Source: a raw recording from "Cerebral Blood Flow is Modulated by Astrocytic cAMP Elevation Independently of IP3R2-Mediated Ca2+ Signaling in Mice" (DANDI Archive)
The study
The authors ask whether raising cAMP in mouse cortical astrocytes, using a blue-light-driven enzyme (bPAC), changes vessel diameter, and whether calcium release through the IP3 receptor type 2 (IP3R2) is needed. IP3R2 knockouts, startle and whisker stimulation are comparisons.

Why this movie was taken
It is one of a set of startle sessions in wild-type and IP3R2 knockout mice. This is a wild-type male, 20 weeks; no light pulse is listed, and whether he was awake is not stated. Somatosensory cortex is seen from above by one-photon macroscope. Left: a red astrocyte calcium indicator, brighter when calcium rises; vessels are dark and single cells are not resolved. Right: smoothed change from the first 30 s, -5% (black) to +5% (white), mid-grey none, with each pixel's slow trend removed, so slow drifts cannot be judged there. Blood volume and movement also change brightness; motion is uncorrected. The whole recording is shown, 0 to 370 s, 186 frames about 2 s apart, each averaging 10 raw frames (5 Hz), so brief events are blurred. Startle times and spatial scale are not recorded. Nobody chose it for an event.

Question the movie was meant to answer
Does astrocyte calcium signal change during a startle session in a wild-type mouse, and if so when and where?

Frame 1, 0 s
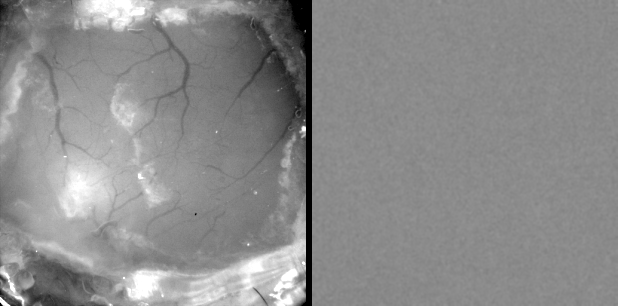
Cortical astrocytes form a near-continuous sheet beneath the branching pial vessels, with fine processes around synapses and endfeet wrapped around penetrating arterioles and capillaries. Here their pooled calcium signal makes the diffuse glow between vessels, and the vessels look dark mainly because haemoglobin absorbs light. The brighter patches within the window could be stronger indicator expression or autofluorescent tissue, so raw brightness does not map resting calcium.

In other work, startle activates the locus coeruleus, whose widely branching axons release noradrenaline across the cortex. Astrocytic alpha-1 receptors then drive Gq and phospholipase C to make IP3, which opens IP3R2 on the endoplasmic reticulum and releases stored calcium within seconds. This mouse has intact IP3R2, so a startle could recruit astrocytes across the whole field almost together, whereas a local sensory input should engage a smaller area. Startle also changes blood volume and makes the animal move, and either can alter the fluorescence.

At this moment nothing local sets one part of the astrocyte network apart: the signal lies evenly about half a percent above the 30 s reference level, with only fine noise and no vessel-shaped pattern. One frame cannot say whether that small excess is calcium, fresh unbleached indicator or blood, and an even map does not mean the astrocytes are silent.

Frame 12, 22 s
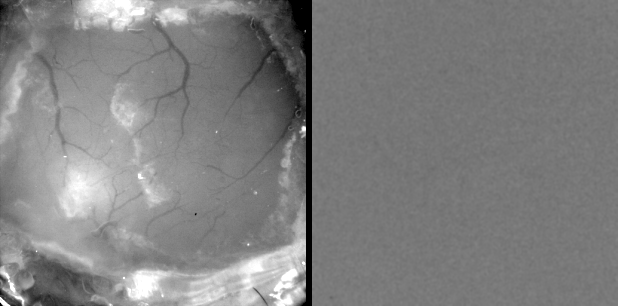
The astrocytes show no recruited calcium response over these 22 s. The signal slides evenly from roughly half a percent above baseline to about a third of a percent below it, without the rise over a few seconds expected if noradrenaline had driven IP3R2 release across the sheet. No patch of cortex leads or lags, so there is no sign of a local sensory response or a spreading wave either.

About two thirds of this uniform decline is over within the first 10 s and the rest is slower. That front-loaded shape fits rapid early indicator bleaching, a lamp settling, or residue from the trend removal. A fall in astrocyte calcium or a diffuse rise in blood volume is possible but cannot be separated from these. The pial vessels keep their apparent calibre and leave no outline in the change map, which argues against marked dilation or tissue movement. Either no startle has yet reached this network, or any response was too small or brief to register here.

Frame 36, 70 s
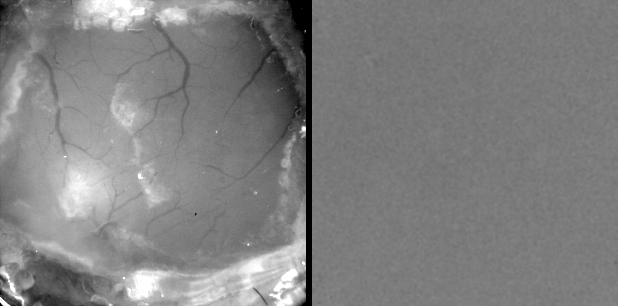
The astrocyte sheet gives its first small shared lift here, just after a brief vascular change. At 38 s the larger pial trunks darken by about a fifth of a percent relative to the tissue beside them, and by 40 s this is gone. The pooled signal then rises from near baseline at 40 s to about 0.2% above it at 42 s, peaks near 0.3% at 48 s, stays mostly raised until 54 s, and falls to about 0.4% below baseline by 62 to 66 s before partly recovering by 70 s. A thin oblique streak among fine pial branches near the bright tissue patches is brighter than its surroundings at 44 and 48 s. This reversal makes simple bleaching a poor explanation for the lift.

More haemoglobin in the light path, from slight dilation or a change in blood content, would darken the trunks for one frame; a small movement or focus shift could also do it. A lift starting a few seconds later and lasting about 12 s has the timing expected of noradrenaline-driven astrocyte calcium, but a passing fall in tissue blood volume would look the same. At this size, and seen once, it could also be spontaneous.

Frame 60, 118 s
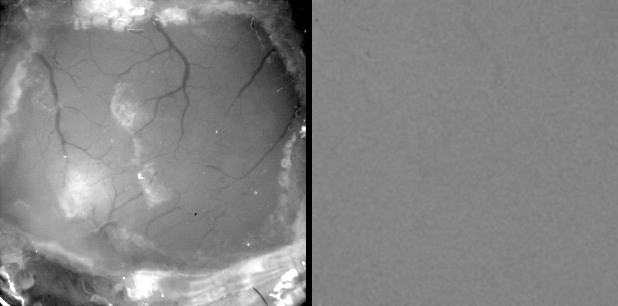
The astrocyte sheet brightens abruptly rather than recovering slowly. Its pooled signal stays about 0.2 to 0.45% below baseline until 92 s, wavers at 94 to 96 s, then steps up by roughly 0.6% between 96 and 98 s. It holds about 0.3 to 0.45% above its earlier level through 114 s, with a short extra lift at 116 s. The step covers nearly the whole cortex, strongest around the middle of the window and weaker on the rim outside it, with no leading patch or spreading front. So sharp, broad and lasting a rise is no drift or bleaching residue, and its breadth and duration would suit noradrenaline-driven astrocyte release.

The rise is complete within one 2 s frame, however, and the oblique streak among the fine pial branches brightens more than its surroundings in that same frame, then returns close to them by 100 s. The streak follows a fine dark vessel, so its brightening probably means less absorbing haemoglobin there, or a slight movement. Blood therefore takes part in at least the first moment of this event.

The step comes 60 s after the brief darkening of the trunks at 38 s. A stimulus given at both times would explain this, but one interval is not enough to tell. At 118 s the upper central trunk leaves a barely visible dark trace, near the noise, and the vessels keep their apparent calibre.

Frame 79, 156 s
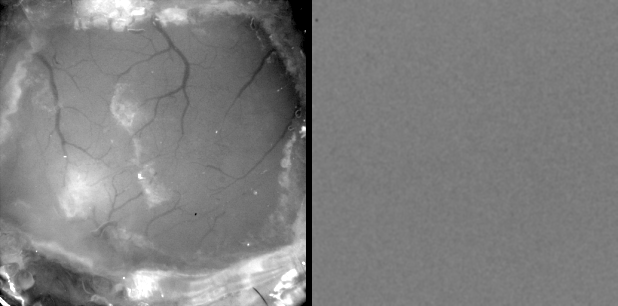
The astrocyte sheet loses the raised level it had held since 98 s, with one last brief lift. At 124 s its signal jumps by about 0.4% across most of the cortex, and by 126 s it has dropped by half a percent to just below baseline. The oblique streak among the fine pial branches brightens with it, as it did at 98 s and at 116 s, and is gone by 126 s. A smaller rise to about 0.2% peaks at 140 s, when the central trunk darkens slightly against its surroundings, and by 150 to 156 s the sheet lies about 0.2% below baseline.

A lift that comes and goes within a single 2 s frame is too brief for the calcium release through IP3R2 described in other work, which builds and decays over several seconds. The streak's narrow shape along a fine vessel fits a momentary fall in haemoglobin, or slight movement, better than locally active astrocytes. The slower decay of the whole sheet over about half a minute after 98 s could still be fading astrocyte calcium, or blood volume returning. The pial vessels keep their apparent calibre.

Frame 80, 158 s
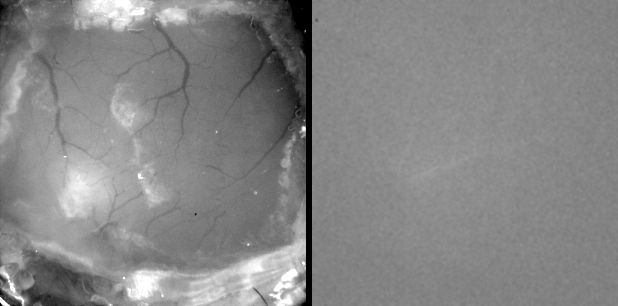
The astrocyte sheet brightens abruptly again: between 156 and 158 s its pooled signal goes from just below baseline to roughly half a percent above it across nearly the whole cortex, a step of about 0.6%. It closely repeats the step at 98 s, in size, in its completion within one frame, and in its strongest place around the middle of the window. It also comes 60 s after that step, which itself came 60 s after the trunks darkened at 38 s. Such regular spacing is unlikely for spontaneous fluctuations and suggests that something timed, probably the startle, reaches this cortex. No stimulus record confirms that, and a timed change in the equipment is another possibility.

The narrow oblique streak along a fine pial vessel again brightens more than the surrounding cortex, as at 98 and 124 s. A lamp change would not single out one vessel, so a brief loss of haemoglobin there, or slight movement, probably adds to the signal; astrocytes or endfeet beside the vessel are less likely. The speed and breadth of the field-wide part would fit the start of noradrenaline-driven release through IP3R2 or a drop in blood volume, and one frame cannot show whether it persists. The large pial trunks leave no clear outline and keep their apparent calibre.

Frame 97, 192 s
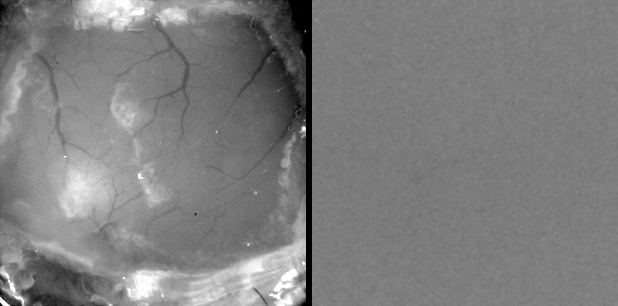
The astrocyte sheet sustains part of the brightening seen at 158 s. About two fifths of the step is lost by 160 s, but the signal then holds roughly 0.3 to 0.45% above its level before the step through 168 s. It sags at 170 to 174 s, lifts again from 176 to 182 s, and is back to slightly below baseline by 192 s. A fast first peak followed by about 10 s of raised signal and a slow decay resembles the course after 98 s. The later part has a duration that noradrenaline-driven astrocyte calcium could produce, whereas the first peak is too quick and brief to be that alone.

The vessels change as the peak passes. At 160 s the central and right pial trunks darken by about 0.15% relative to the tissue, for one frame, while the streak has already lost its extra brightness. Trunks that gain haemoglobin just after a fine vessel seems to lose it suggest a brief redistribution of blood, although a flinch that shifts the tissue slightly could do both. The raised signal that follows may therefore be partly haemodynamic too.

At 192 s a very faint dark trace lies along the streak, so this vessel dims as well as brightens, which fits changing haemoglobin or slight movement better than illumination.

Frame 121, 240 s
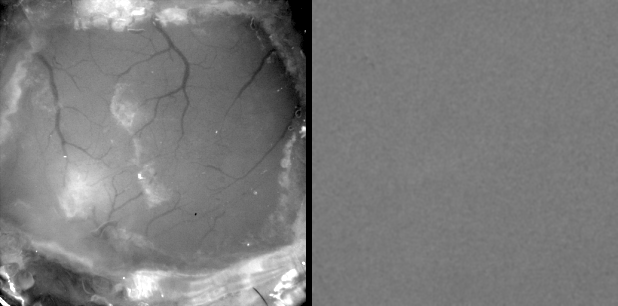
The astrocyte sheet steps up for the third time, again 60 s after the last. Its signal wavers around or below baseline until 216 s, with a brief small lift at 208 s, then rises by about 0.4% between 216 and 218 s across nearly the whole cortex. It stays raised through 228 s, dips at 230 s, is up again at 232 s and is slightly below baseline by 236 to 240 s. Abrupt steps at 98, 158 and 218 s with the same course make chance, drift and bleaching poor explanations. The simplest reading is a repeated stimulus, probably the startle, although its times are not recorded.

What the cortex is doing in response remains open. About 10 s of raised, nearly even signal could be noradrenaline-driven astrocyte calcium, or less blood in the light path. The oblique streak along the fine vessel is clearest at 218 s, in the first frame of the step, and only faint at 208, 224 and 232 s. That again places a local blood or movement effect at the onset, while the more even raised signal follows.

Beside the left pial trunk, a tiny strand near a fine branch goes from bright at 224 s to dark at 232 and 240 s. Such a confined reversal probably reflects a small shift or local blood change, not astrocyte calcium.

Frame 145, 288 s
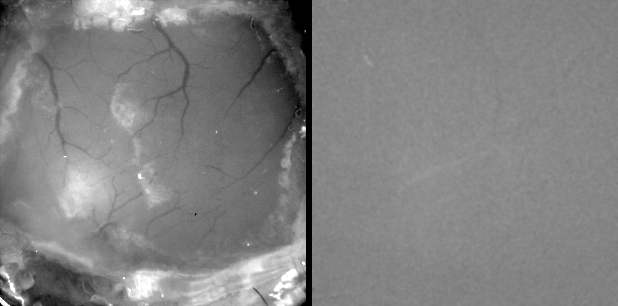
The astrocyte sheet responds in two stages. From 258 to 276 s it lies mostly 0.25 to 0.35% below baseline, then steps up by about 0.4% between 276 and 278 s, 60 s after the step at 218 s and so on the same schedule. It stays near baseline until 286 s and then peaks about 0.4% above it at 288 s across nearly the whole cortex. The first stage repeats the abrupt, field-wide onset seen before, though more weakly. The second, 10 s later, is larger than the first, so it could be a delayed astrocyte rise, but one frame cannot show whether it lasts.

The oblique streak is bright at 288 s as a longer line, while parts of the central pial trunk look faintly darker than the brightening tissue. An illumination change alone would brighten both by the same fraction. Astrocyte calcium rising as the trunk fills slightly could explain the contrast; so could redistributed blood or slight movement. The streak had also flashed at 274 s, before the step and with the tissue still low, so it does not simply follow the field-wide signal.

Beside the left trunk, the tiny spot brightens from the mid 240s, peaks about 1% above its surroundings near 264 s and then fades slowly. Its slow, separate course probably reflects local blood content or a small shift.

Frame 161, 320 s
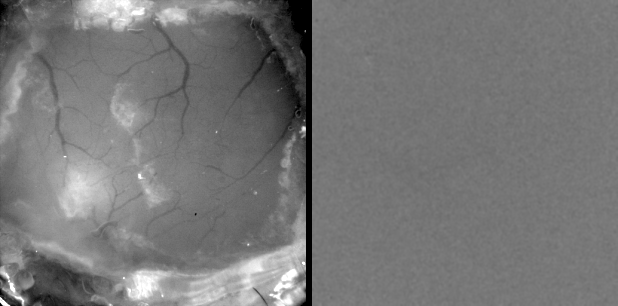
The astrocyte sheet lets its raised signal decay. The lift at 288 s is one frame long, falling by about a third of a percent at 290 s, and a second short lift follows at 294 s. Beneath these brief peaks the signal stays about 0.2 to 0.3% above its level before the 278 s step until 300 s, then eases to about 0.4% below baseline by 320 s, almost evenly across the cortex. A raised level lasting some 20 s after the step, then a slow return, is the course seen after the earlier steps. It could be weak astrocyte calcium, but a shared change in blood volume would decay in the same way, and the single-frame peaks are too brief for calcium release through IP3R2.

The oblique streak separates from the sheet. It is faint at 294 s while the tissue is bright, then flashes for single frames at 304, 310 and 316 s with the tissue near or below baseline, and leaves at most a faint dark trace by 320 s. Flashes every 6 s or so along one fine vessel fit local haemoglobin changes or slight movement best, though local astrocyte calcium is not excluded. The tiny spot beside the left trunk also fades, while the trunks keep their calibre.

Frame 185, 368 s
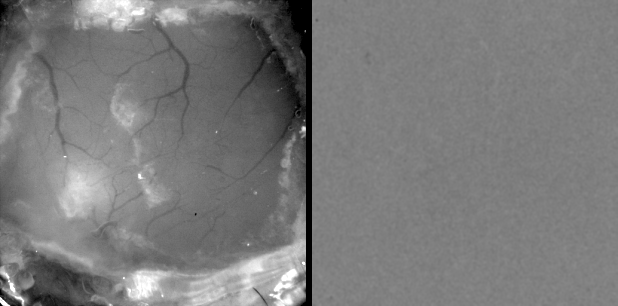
The astrocyte sheet responds once more before the end. After a low of about 0.4% below baseline at 332 s, its signal climbs through 334 to 338 s and reaches about 0.4% above baseline at 340 s, a swing of nearly 0.8% in 8 s. The peak falls at the next 60 s mark, one frame late, but the climb begins before that mark, so this rise is less clearly tied to it. It fades by 344 s, with short lifts at 348 and 364 s. There is no leading patch or spreading front. The oblique streak brightens at 336 s, before the peak and with the tissue near baseline, and is not prominent at 340 s, so the field-wide rise does not need that vessel.

At 368 s the upper central pial trunk leaves a faint bright trace, after a slight darkening at 366 s, perhaps from changing haemoglobin or a small shift. The spot beside the left trunk has turned dark and deepens from 344 s, a local change the sheet does not share.

Overall, the abrupt lifts at 98, 158, 218 and 278 s, probably with the weaker events near 38 and 340 s, follow one 60 s schedule, so the cortex very likely responds to a timed stimulus. That is not proof of IP3R2 release: in the two knockout sessions compared, steps on the same schedule are at least as large. Blood, movement or IP3R2-independent calcium could therefore carry much of the signal.

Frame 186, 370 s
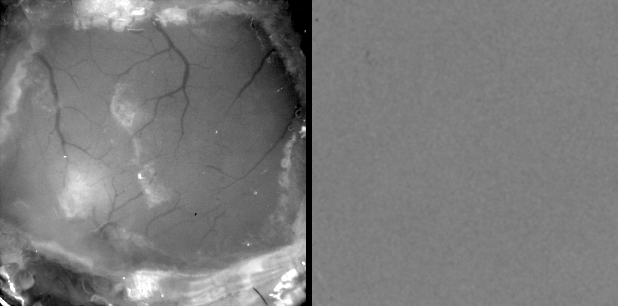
The astrocyte sheet does not visibly change over these last 2 s: its pooled signal stays close to baseline across the cortex, with no patch brightening, so the recording ends about half a minute after the last field-wide lift of the 60 s series, when the signal has settled.

Beside the left pial trunk, the small dark spot persists and now looks like a short, slightly hooked line near a fine branch. That narrow shape suits slightly more haemoglobin in a small vessel, or a small displacement of its edge, better than a fall in astrocyte calcium, which has no obvious reason to be so confined. The faint bright trace I noted over the central trunk at 368 s is no longer evident, so it was probably noise or a momentary shift rather than a vascular change.

This quiet ending leaves the overall reading unchanged: the cortex brightened weakly on a regular schedule that probably marks the startles, but the signal alone cannot say how much of that was astrocyte calcium.

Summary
Cortical astrocytes tile the tissue beneath the pial vessels and contact synapses and vessel walls. In other work, startle makes locus coeruleus axons release noradrenaline, which drives astrocytic calcium release through IP3R2 within seconds, often across wide areas; an air puff to the face raises astrocyte calcium strongly (PMC6981284). Here the pooled signal stays within about half a percent of baseline, but it does not wander at random. It steps up across nearly the whole cortex, within a single 2 s frame, at 98, 158, 218 and 278 s (0.4 to 0.6% each), with weaker, less sharply timed events at 38 to 42 s and 340 s. The spacing is 60 s. Averaged over these events, the signal stays about 0.35% above its earlier level for roughly 10 s and decays over the next 20 s. No patch led or spread.

The vessels kept their apparent calibre. A fine vessel running obliquely near the bright patches flashed in the first frame of the 98, 158, 218 and 278 s steps, and at other times too. The central trunk darkened for single frames at 38 and 160 s, and again at 288 s, probably through changing haemoglobin or slight movement.

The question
Yes: the signal changes, weakly, over nearly the whole window and on a regular 60 s schedule that probably marks the startles, although their times are not recorded. Four other startle sessions, each in a different mouse, support the schedule: two IP3R2 knockouts and one wild type step up clearly at the same times, and another wild type only weakly. Chance is therefore unlikely. The pattern picks out particular vessels and is about half as strong on the rim outside the window, so a lamp change alone does not explain it, though a timed equipment effect is not fully excluded.

Whether this is astrocyte calcium is not settled. The knockout steps (about 0.6%) are at least as large as this wild type's (about 0.4%), so the fast step does not need IP3R2. Knockout astrocytes keep only small, sporadic calcium events in other work (PMC12293227). Fluorescence from a calcium-insensitive protein can change by about 1% when a mouse starts to run, through blood alone (PMC12119086), which is larger than anything here. The first frame is therefore probably mostly blood or movement. The following 10 s could include astrocyte calcium, which lags noradrenaline by several seconds in other work (PMC10089924), but could equally be blood volume. A few mice per genotype cannot settle this.

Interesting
1. The steps recur every 60 s in wild type and knockout. They probably are startle responses carried largely by blood, movement or IP3R2-independent calcium. I am confident of the timing, fairly confident of the startle link, and unsure of the source. Stimulus times, more mice, a calcium-insensitive fluorophore and haemoglobin reflectance imaging would test it.

2. The oblique streak follows a fine vessel. It brightens in the first frame of the clear steps and flashes alone at 274, 304, 310, 316 and 336 s. Less absorbing blood, or slight movement, is likelier than perivascular astrocyte calcium. I am confident it is that vessel. Faster imaging of the vessel with labelled plasma, after motion correction, would separate these.

3. The spot beside the left trunk brightens from the mid 240s to a peak near 264 s, fades, and is a dark hooked line by 370 s, on no stimulus schedule. A small vessel may be changing its filling slowly, or its edge may be shifting. I am confident of the reversal, but not that it is physiological. Registering the raw frames and labelling plasma would test this.

